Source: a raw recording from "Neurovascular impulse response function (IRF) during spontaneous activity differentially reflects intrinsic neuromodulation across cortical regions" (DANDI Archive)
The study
The authors image the dorsal cortex of awake, head-fixed mice by wide-field microscopy during spontaneous activity, recording neuronal calcium, a neuromodulator (norepinephrine or acetylcholine) and hemoglobin together, with pupil size, whisking and body movement.

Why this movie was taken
It is one of many resting recordings, not chosen for what it shows; it may be uneventful. Female Thy1-jRGECO1a mouse, acetylcholine sensor, no stimulus. One hemisphere, front up, midline at right. Four simultaneous panels of the same field, brighter meaning more, left to right: calcium (jRGECO1a dF/F), acetylcholine (GRAB-ACh dF/F), total hemoglobin change (blood volume), deoxyhemoglobin change. The 188 frames cover 0 to 37.4 s, 0.2 s apart, each averaging two raw frames; scale not recorded. Single cells are not resolved. Images are smoothed changes from baseline, contrast set for this movie, black outside the mask; no motion or bleaching correction was added. Vessel outlines or dimming in panels 1-2 can be artefacts. Pupil (fraction of eye diameter): 0.65 at first, 0.39 at 9-10.5 s, 0.71 at 16.5-18 s, 0.47 at 19.5-21 s, then about 0.62 from 28.5 s. Whisking rises slightly at 6-7.5 s and 15-18 s.

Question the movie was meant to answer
How do spontaneous calcium activity, acetylcholine and blood signals relate over time, across cortical regions and with arousal?

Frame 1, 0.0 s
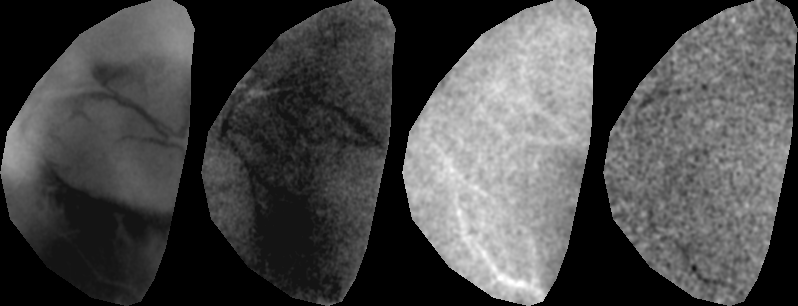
The dorsal cortex of an awake mouse couples three systems here. Thy1-expressing neurons, mostly pyramidal cells, report calcium through jRGECO1a, summed over many cell bodies and processes. Basal forebrain axons release acetylcholine, which GRAB-ACh detects at cell membranes. Pial and penetrating arterioles set local blood volume. In other work, active neurons and neuromodulators relax or constrict arteriolar smooth muscle, so blood volume follows within about a second or two, and fresh inflow washes out deoxyhemoglobin. Without a stimulus, the recording asks how these signals track each other and arousal.

At the start the pupil is fairly wide (0.65), suggesting moderate to high arousal, yet the cortex is not uniformly active. Calcium is highest at the lateral margin, probably lateral somatosensory cortex, intermediate frontally, and low across posterior, presumably visual, cortex behind a sharp border. Acetylcholine signal is low over much of the field, lowest in central posterior cortex, so the wide pupil does not coincide with a high sensor signal everywhere; the dark vessel lines show that hemoglobin absorption lowers it. Blood volume is raised broadly, less near the posterior midline, and most along a branching posterolateral vessel, probably a dilated artery because most of it has no matching deoxyhemoglobin line, and along the posterior edge. Deoxyhemoglobin is patternless apart from faint dips along posterior-edge and medial vessels, probably veins carrying well-oxygenated blood, perhaps after activity before the recording began.

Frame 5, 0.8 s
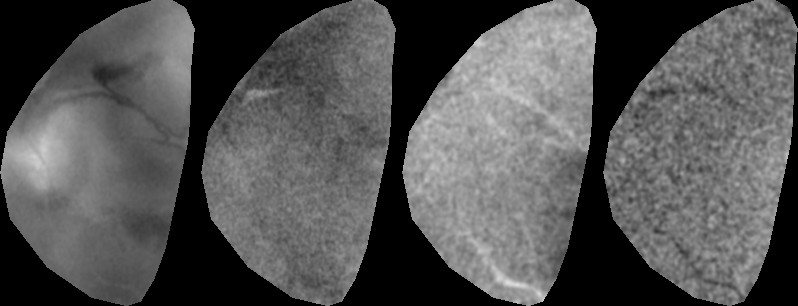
Cortical activity is moving between regions rather than rising everywhere together. Calcium first strengthens in anterolateral cortex (0.2-0.4 s), then posterior cortex leaves its low state and briefly peaks at 0.6 s. By 0.8 s activity is strongest in lateral, probably barrel, cortex, with a weaker medial frontal rise. Fast switching like this probably reflects corticocortical and thalamocortical volleys; jRGECO1a decay blurs their exact order. The posterior low was therefore a passing state, not a fixed regional difference.

Acetylcholine also rises, most in the central and posterior cortex that began low, with its largest step alongside the posterior calcium jump. Basal forebrain release may accompany this activation, but neither clearly leads at 0.2 s sampling, and shared optical contamination could contribute. Anterolateral acetylcholine dips again by 0.8 s.

Blood volume instead drifts down, especially posteromedially, although an anterior vessel stands out more as the posterolateral branch fades. Any response to this activity would need longer to develop, so the decline probably continues an earlier vascular event.

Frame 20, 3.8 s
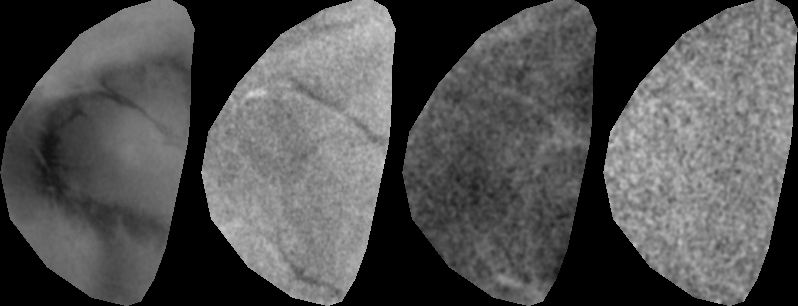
Lateral cortex now swings between active and quiet states while medial cortex changes less. The calcium focus moves into anterolateral cortex by 1.2 s. A crescent-shaped low then forms through lateral, probably somatosensory, cortex and deepens by 2.4 s. The anterolateral margin flares at 3.2 s and the crescent partly returns by 3.8 s. Its sharp borders suggest that connected areas fall silent together, probably through loss of shared excitation.

Acetylcholine falls laterally and posteriorly by 2.4 s, then rises broadly by 3.8 s, most anteriorly. Its rise begins before the 3.2 s flare but outlasts it, so release is probably not tied to that focus alone.

Blood volume in posteromedial cortex bottoms at 1.2 s and recovers at 2.0 s, possibly a delayed response to the 0.6 s activation, although the whole field rises with it. After 2.0 s it falls widely, steeply from 2.8 s and deepest laterally, and is still falling at 3.8 s, well after the calcium trough, which fits neurovascular coupling. Reduced hemoglobin absorption could inflate the late acetylcholine rise. Deoxyhemoglobin rises to 1.4 s, falls to a low at 2.6 s, just after the blood-volume peak, and rebounds. The swing is field-wide, which fits washout, or a shared optical shift, better than local metabolism.

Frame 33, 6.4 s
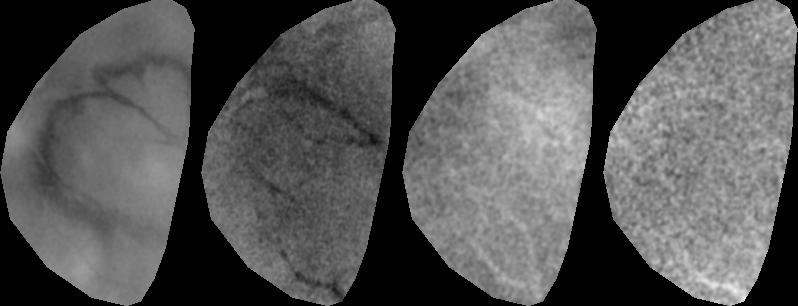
Activity passes between regions as a chain, and the blood supply then follows. Calcium rises in medial frontal-central cortex at 4.2 s, appears in lateral, probably barrel, cortex at 4.6 s and lasts there to about 5.6 s, and reaches posterior cortex by 5.6 s, just after a patch of presumed visual cortex went quiet. The field dims abruptly at 5.8 s; medial central cortex then flares at 6.0 s and subsides by 6.4 s.

Acetylcholine echoes the lateral focus, posterior low and posterior rise, suggesting locally patterned release or optical crosstalk. It then falls with the 5.8 s calcium drop and keeps falling, just as whisking picks up slightly, so this release does not simply follow movement. Rising hemoglobin absorption could exaggerate the fall.

Blood volume stays low until 5.2 s, then climbs, most medially, 1-2 s after the first activation, as neurovascular coupling predicts. Deoxyhemoglobin builds along vessels running toward the midline and along the posterior edge, then falls broadly from 6.2 s, about a second after blood volume began to rise, consistent with washout. These vessels are therefore probably veins.

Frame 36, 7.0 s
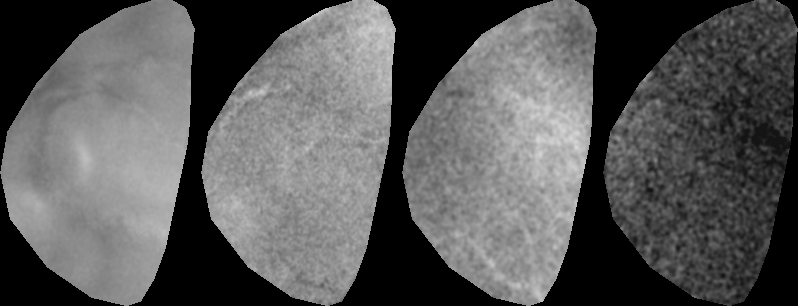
Lateral cortex leaves its quiet state and recruits a new local focus, while medial cortex receives the blood-flow response to its earlier activity. The crescent-shaped calcium low largely fills in by 6.8 s as the lateral margin strengthens. At 7.0 s a compact, elongated patch inside the crescent, probably barrel cortex, becomes active, perhaps a local thalamocortical or recurrent burst.

Acetylcholine stays low medially at 6.6 s, then rises across the field by 7.0 s, most frontally, within the slight whisking increase. Blood volume has not fallen comparably, so reduced total hemoglobin does not readily explain the rise. The simultaneous calcium rise and steep deoxyhemoglobin drop could, however, supply much of it through crosstalk and lower absorption; widespread basal forebrain release remains possible for the rest.

Deoxyhemoglobin drops steeply, deepest in medial central cortex where blood volume is highest, about 1 s after that region's calcium flare. Inflow probably exceeds oxygen use there, although part of the field-wide drop could be a shared optical shift.

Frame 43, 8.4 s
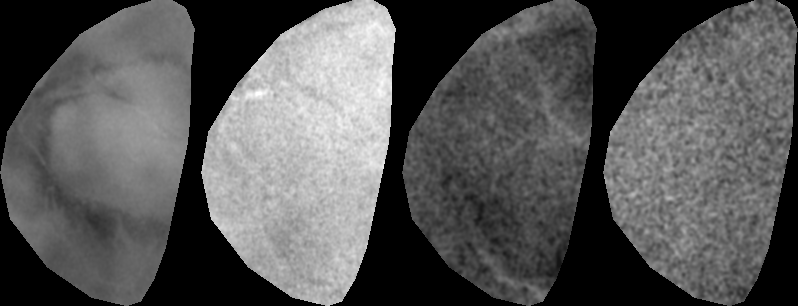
Cortical activity retreats into a central core while the blood-flow response from the last cycle ends. Posterior, presumably visual, cortex falls silent abruptly at 7.2 s, behind a sharp border. The barrel-like focus persists and strengthens again at 7.6 s along with the lateral margin. Activity then appears in medial frontal cortex at 8.0 s; by 8.4 s lateral and posterior areas form a quiet rim around more active central cortex.

Acetylcholine dips with the posterior calcium, then climbs everywhere, even where calcium stays low, so the rise does not mirror local firing. Part could be widespread release, but blood volume now falls, so reduced absorption probably inflates it. A similar pairing occurred at 3.8 s.

Blood volume declines slowly until 7.6 s, then steeply, deepest near the silenced posterolateral cortex about a second after its calcium loss. That fits withdrawn neuronal drive, although the field-wide fall suggests an added global constriction or vasomotion. Deoxyhemoglobin stays low until 7.6 s, then rebounds as washout wanes.

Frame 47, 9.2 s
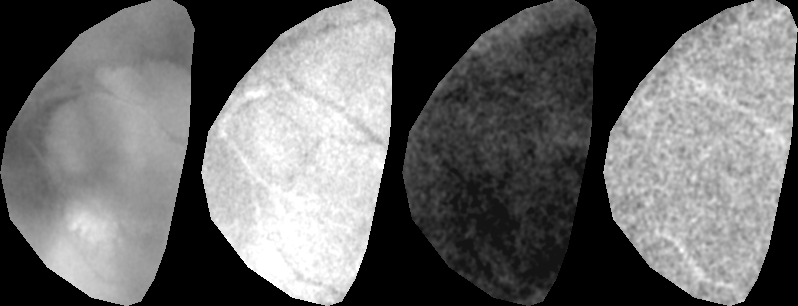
Cortex shifts from a sustained central core to brief, region-specific bursts as the pupil narrows to its smallest. Medial central cortex quiets by 8.6 s, a small anterolateral frontal focus flares at 8.8 s, and the barrel-like patch and medial central cortex then fire together at 9.0 s. At 9.2 s both subside as the previously silent posterior, presumably visual, cortex erupts around a compact focus. The simultaneous pair suggests shared thalamic or corticocortical drive, and the posterior burst may be a rebound from silence.

Acetylcholine dips slightly by 8.8 s, then jumps over the barrel-like patch at 9.0 s and most strongly posteriorly at 9.2 s. It matches calcium within a frame, so local release or optical crosstalk is likely, and lower hemoglobin absorption may raise the overall level. High sensor signal thus coincides with a small pupil.

Blood volume sinks further, deepest posteriorly, too early to answer these bursts. Deoxyhemoglobin rises along probable veins as inflow wanes.

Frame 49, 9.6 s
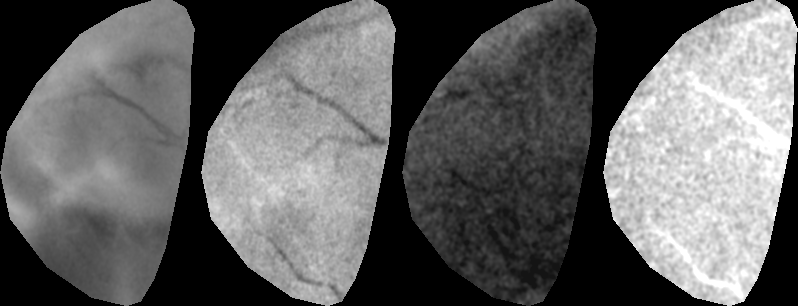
Posterior, presumably visual, cortex ends its burst within 0.4 s, and activity passes to the cortex just in front of it. By 9.4 s its compact focus has faded while a small anterolateral frontal focus flares and the barrel-like patch quiets. At 9.6 s posterior cortex is silent behind a sharp border, and a band along its front edge, probably posterior parietal and adjoining somatosensory cortex, becomes active with a spot at the lateral margin. Synchronous loss of excitation, perhaps with local inhibition, could end the burst.

Acetylcholine falls everywhere, last posteriorly, leaving slightly higher signal over the active band and lower signal over silenced cortex. Such a fast fall probably includes optical crosstalk, since unbinding from this sensor family often takes longer; rising deoxyhemoglobin absorption, visible as darkening veins, may add to it.

Deoxyhemoglobin climbs steeply, most in the probable veins, while blood volume stays low: oxygen use continues on reduced inflow, although the field-wide part may be optical. Blood volume recovers slightly posteriorly, too little to call a response.

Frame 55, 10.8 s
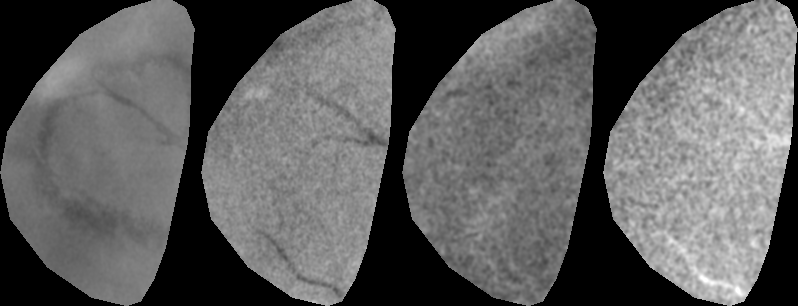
Cortex fires another posterior burst at low arousal, and blood flow then recovers. Posterior, presumably visual, cortex stays quiet at 9.8 s, then reactivates around a compact focus at 10.0 s as anterolateral cortex flares. The focus lasts until 10.4 s, when activity has moved from the lateral margin into the barrel-like patch and medial central cortex. Both fade by 10.6 s, leaving the crescent-shaped low, and an anterolateral frontal focus ignites at 10.8 s. A second burst soon after silence supports rebound, though renewed thalamic input could also explain it.

Acetylcholine briefly favours posterior cortex at 10.0 s, then falls broadly while the pupil is still small. Reduced release is plausible, but rising hemoglobin absorption probably deepens the fall.

Blood volume climbs everywhere, with a faint local maximum by 10.8 s near the posterior focus. That fits neurovascular coupling to the 9.2 and 10.0 s bursts on top of a global dilation. Deoxyhemoglobin drops and most venous contrast fades, consistent with washout; the posterior vein clears last.

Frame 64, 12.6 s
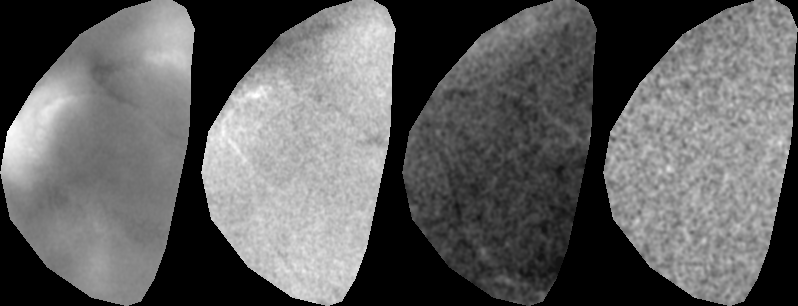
Cortex turns from patchy activity to strong co-activation of lateral and medial frontal areas, while the blood-volume rise ends. Posterior, presumably visual, cortex falls silent by 11.2 s as a focus appears at the lateral margin. A frontal-lateral focus flares at 11.6 s, then activity spreads through lateral, probably somatosensory, cortex from 12.0 s and intensifies along the margin to 12.6 s, alongside medial frontal cortex; the barrel-like patch itself stays low. This pairing may reflect reciprocal sensory-motor connections, or shared thalamic drive. Posterior cortex partly recovers.

Acetylcholine first drops medially and posteriorly, following the posterior silence, then climbs everywhere from 11.6 to 12.6 s. Widespread release is possible, but blood volume falls concurrently and vessel-shaped lines brighten in lateral cortex, so reduced absorption probably contributes, as at 3.8 and 8.4 s.

Blood volume falls steeply after 12.0 s, deepest centrally and posteromedially, about a second after posterior silencing. The new lateral activity is too recent for its own response. Deoxyhemoglobin loses its venous contrast by 11.4 s and keeps falling to 12.0 s, completing washout, then climbs as inflow wanes.

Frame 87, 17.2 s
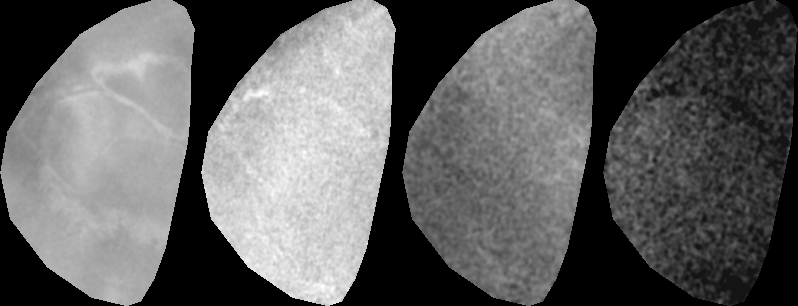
Cortex passes from its low-arousal alternation of active and silent regions into a more uniform, aroused state. The lateral burst ends by 13.4 s and the lateral margin flares again at 14.0 and 14.6 s; otherwise activity stays frontal until frontal cortex too quiets briefly at 15.2 s. From 15.8 s, as the pupil widens to its maximum and whisking rises slightly, central, barrel-like and then posterior cortex join in, peaking together at 16.2 s, and by 17.2 s calcium is evenly raised. Bright vein-shaped lines there match falling deoxyhemoglobin, so reduced absorption probably inflates part of this rise.

Acetylcholine falls by 14.2 s, then climbs from 15.6 s, first centrally and posteriorly, then everywhere. Blood volume is not falling centrally or posteriorly, so this is better evidence for arousal-linked basal forebrain release than the earlier rises, although the simultaneous calcium rise and lower deoxyhemoglobin could supply much of it.

Blood volume bottoms posteromedially at 13.4 s as deoxyhemoglobin surges in veins. Frontal volume then recovers first, 1-2 s after the frontal-lateral activation, as neurovascular coupling predicts; posterior recovery lags. Deoxyhemoglobin sinks to about its 7.6 s low, lowest frontally and in veins, this time with little rise in overall blood volume, so faster flow may be supplying more oxygen than is used.

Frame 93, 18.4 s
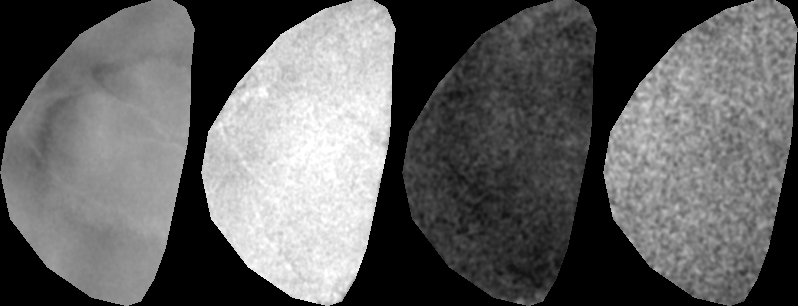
Cortex leaves its evenly active, aroused state as the surge of oxygenated blood ends. Calcium drifts down from 17.4 s, leaving central activity longest. The crescent-shaped lateral low then returns within about 0.2 s at 18.2 s and extends anterolaterally by 18.4 s. Such abrupt silencing again suggests that connected areas lose excitation together, probably as arousal starts to wane.

Acetylcholine stays high, peaking broadly around 17.6 s and remaining strongest centrally and medially, although calcium falls. It therefore does not simply mirror calcium, and sustained basal forebrain release or slow sensor decay could explain it. Falling blood volume and bright vessel lines suggest that reduced absorption also props it up.

Blood volume falls, steeply after 18.0 s and deepest posteriorly. It begins before the lateral silencing, so arousal-linked noradrenergic constriction is possible, though not measured here. Deoxyhemoglobin climbs field-wide, last along the medial vein, as washout wanes. The bright veins in the calcium signal fade in parallel, supporting the absorption artefact suspected at 17.2 s.

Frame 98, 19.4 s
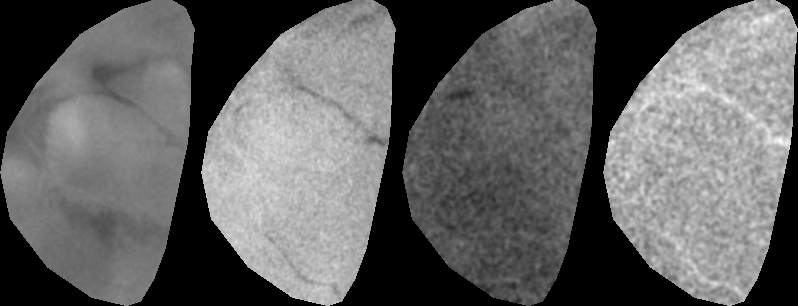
Cortex begins to leave its uniform state as the pupil narrows. The lateral calcium low shrinks to the barrel-like patch by 18.6 s, and at 18.8 s the lateral and anterolateral margin activates while the front of posterior, presumably visual, cortex goes quiet. By 19.4 s calcium has dropped across most of the field and a frontal area falls silent, while the barrel-like patch alone strengthens; medial frontal cortex merely dims less. A local thalamocortical or recurrent burst could isolate the patch as shared drive wanes.

Acetylcholine falls steadily across the field, most frontally, and does not follow the barrel-like flare. Waning basal forebrain release fits the falling arousal, but vein-shaped lines darken as deoxyhemoglobin builds in the same vessels, so absorption exaggerates the drop.

Deoxyhemoglobin climbs in the veins from 18.8 s, indicating continued oxygen extraction on reduced inflow. Blood volume bottoms near 18.6 s and edges up, too early to answer the new activity. A short anterolateral segment darkens, possibly a constricted vessel.

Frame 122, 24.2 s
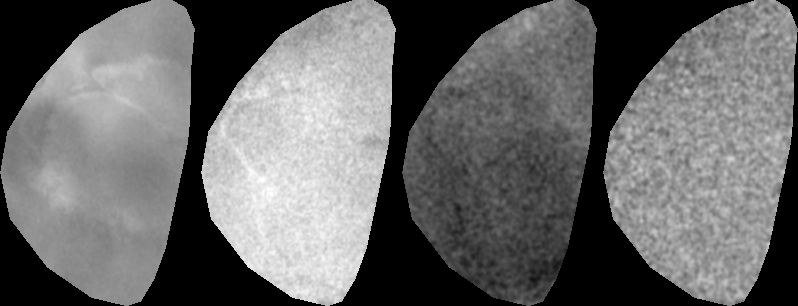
Cortex bursts region by region, starting at low arousal (pupil 0.47), and blood volume swings with it. Barrel-like cortex fires at 20.4 s, a focus behind it and a frontal strip at 20.8-21.0 s, and medial central cortex most strongly at 21.4 s. The field is quiet by 22.4 s, and only the anterolateral margin stands out at 22.6 s. Barrel-like cortex restarts at 23.2 s; frontal, central and presumed parietal cortex co-activate at 23.4 s, anterolateral cortex joins by 23.6 s, and by 24.2 s the posterior band has shrunk to a lateral focus. Frontal-parietal pairing suggests shared thalamic or reciprocal drive.

Blood volume is low posteriorly from 21.0 s, then jumps to a medial and frontal peak at 22.2-22.4 s and falls again. The peak comes 0.8-1 s after the medial central burst in the same territory, which fits neurovascular coupling, although ongoing vasomotion would look similar. Deoxyhemoglobin peaks at 21.8 s, then falls with inflow.

Acetylcholine is high when blood volume is low. Low-volume vessels, probably constricted arteries, appear bright in the sensor signal, so absorption clearly contributes; release is uncertain, though higher posterolateral signal at 21.0 and 23.4 s partly overlaps calcium.

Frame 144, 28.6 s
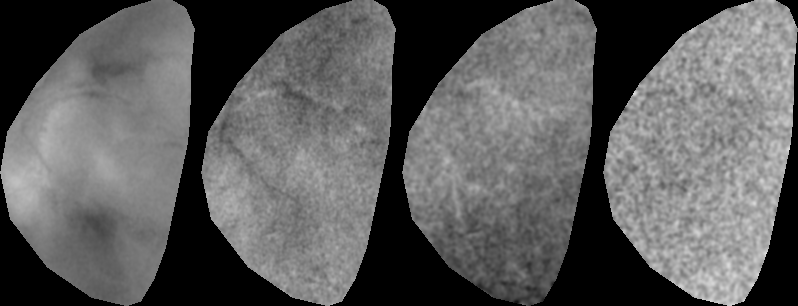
Activity stays mostly in lateral and central cortex while posterior cortex is repeatedly quiet, and blood volume takes on a similar layout. Lateral, probably barrel, cortex fires at 25.0 s, and anterolateral and frontal cortex by 25.6 s. Frontal cortex then quiets. Posterior, presumably visual, cortex is silent behind a sharp border at 27.2 s, partly recovers by 27.8 s, and keeps a focal low at 28.6 s beside an active lateral margin.

Blood volume dips centrally at 26.4 s and posteromedially to 27.0 s as deoxyhemoglobin rises field-wide, then rises frontally and laterally to 28.6 s, fitting neurovascular coupling to the sustained lateral activity. Its branching vessels stand out without matching deoxyhemoglobin, so they are probably dilating arteries, including the posterolateral branch that was raised at the start. A medial vein holds deoxyhemoglobin only briefly at 27.2 s.

Acetylcholine signal peaks at 25.8 s with the frontal activity, then falls overall, frontally first, although the pupil ends wider. Vessel lines bright at 24.2 s are dark by 28.6 s, so absorption by dilated arteries exaggerates the fall and reduced release cannot be concluded.

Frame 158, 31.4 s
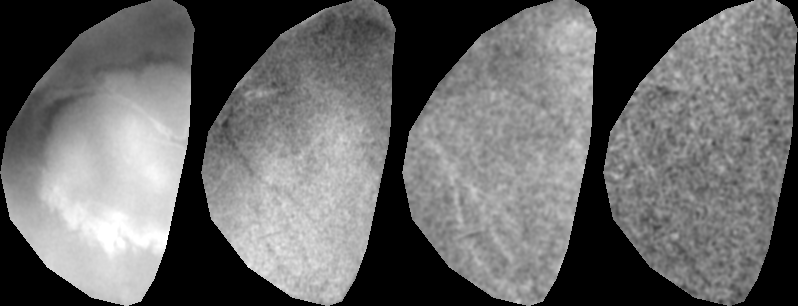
Activity moves from the anterolateral margin to posterior cortex, flashes along the lateral crescent, then builds into one of the largest co-activations so far, although the pupil stays near 0.62. The margin flares at 29.0 s. The focal low at the front of presumed visual cortex becomes active from 29.2 s. At 29.8 s the usual crescent-shaped low inverts: the lateral arc and the front of visual cortex fire together, with a medial frontal strip, and only the posterior focus persists past 30.0 s, which again fits rebound or renewed thalamic drive. Barrel-like cortex ignites at 30.8 s; by 31.4 s central, lateral and presumed parietal cortex fire together, sharply bounded by quiet anterolateral and frontal cortex. Recurrent excitation probably recruits this connected territory.

Acetylcholine dips frontally to 29.6 s, where blood volume is high and arteries darken the signal, so absorption contributes. It stays higher posteriorly and rises centrally by 31.4 s without copying the calcium borders, so release is possible beyond crosstalk.

Frontal blood volume peaks around 29.0-29.6 s as deoxyhemoglobin falls and veins clear, consistent with washout. Posterior volume recovers by 30.4-31.0 s, roughly a second after its calcium focus, as neurovascular coupling predicts. The 31.4 s surge is too recent for its own response.

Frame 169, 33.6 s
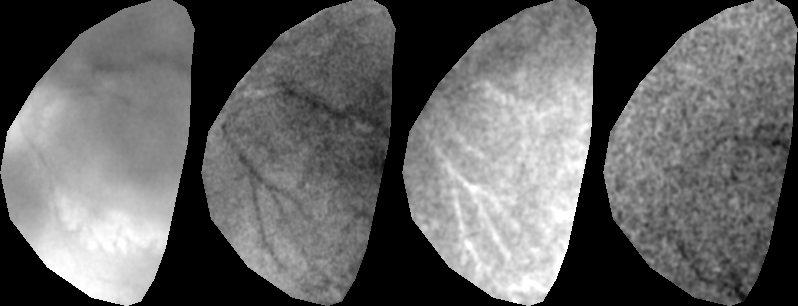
Central, lateral and presumed parietal cortex now fire in repeated synchronous bursts rather than a single surge. At 31.8 s posterior and parietal cortex fire strongest, with the elongated barrel-like patch standing out in front; activity weakens at 32.0-32.2 s, recovers at 32.4 s and peaks at 32.6 s. The territory falls quiet at 32.8 s, except for the parietal band and posterior cortex, then erupts at 33.2 s in its strongest burst yet. By 33.6 s it has collapsed, leaving the anterolateral margin and posterior cortex active. Recurrent or thalamocortical excitation, ended by inhibition or adaptation, probably drives this cycling.

Blood volume falls frontally to 32.2 s, about a second after frontal cortex was quiet, then climbs medially and posteriorly, filling central cortex and the branching posterolateral arteries by 33.6 s while frontal cortex lags. This layout and the 1-2 s delay fit neurovascular coupling to the 31.4-32.6 s activity; 33.2 s is too recent. Deoxyhemoglobin falls medially and veins turn dark, indicating washout.

Acetylcholine signal briefly rises centrally with the 33.2 s burst, suggesting crosstalk or local release, then drops medially. Its dark arteries implicate absorption in that fall.

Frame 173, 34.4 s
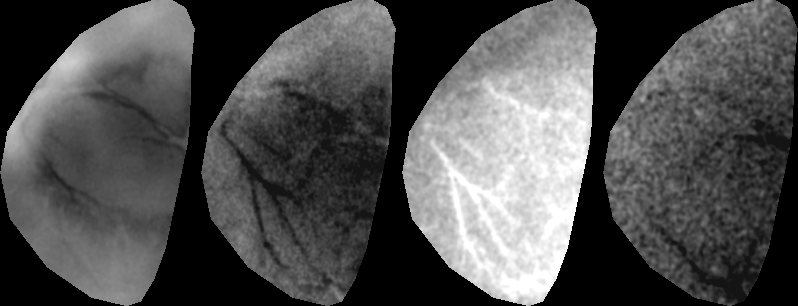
The territory that fired at 33.2 s now falls silent just as its blood supply peaks. Posterior calcium drops sharply by 33.8 s while the lateral and anterolateral margin flares briefly, and by 34.0 s activity is nearly even. Lateral, probably barrel, cortex then quiets at 34.2 s, and central and presumed parietal cortex join it by 34.4 s, leaving the anterolateral margin and frontal cortex more active. Adaptation or inhibition after the bursts probably withdraws the recurrent excitation this territory shares. Dark artery lines show that absorption deepens the apparent calcium low.

Blood volume peaks around 34.0-34.2 s in central and posteromedial cortex and the branching arteries, about a second after the 33.2 s burst, as neurovascular coupling predicts. Deoxyhemoglobin keeps falling, lowest in the medial and posterior veins: inflow outpaces oxygen use.

Acetylcholine signal holds until 34.2 s, then drops centrally with calcium. Blood volume is no longer rising, so absorption alone cannot explain that step; crosstalk probably contributes.

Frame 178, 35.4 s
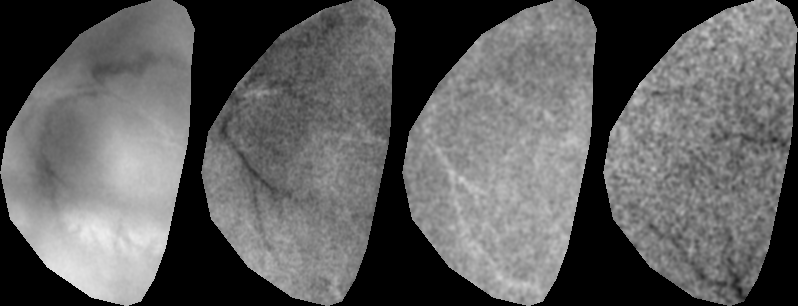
Posterior, presumably visual, cortex goes through another silence-to-burst cycle while blood flow withdraws from the territory that fired at 33.2 s. Parietal and posterior activity recovers by 34.6 s beside a brief anterolateral frontal flare. At 35.0 s the lateral margin activates as a frontal patch goes quiet; posterior cortex is silent behind a sharp border by 35.2 s. By 35.4 s it erupts together with medial central cortex, while barrel-like cortex stays low. Repeated bursts just after silence favour rebound, though a shared thalamic volley could drive both areas.

Blood volume falls steadily and its arteries fade, beginning about a second after the 33.6 s collapse, as withdrawn neuronal drive predicts. Deoxyhemoglobin rises as washout wanes; veins stay low longest.

Acetylcholine signal recovers centrally as blood volume falls, so absorption contributes. At 35.4 s it drops frontally but stays higher posteriorly, partly following calcium, which suggests crosstalk or local release.

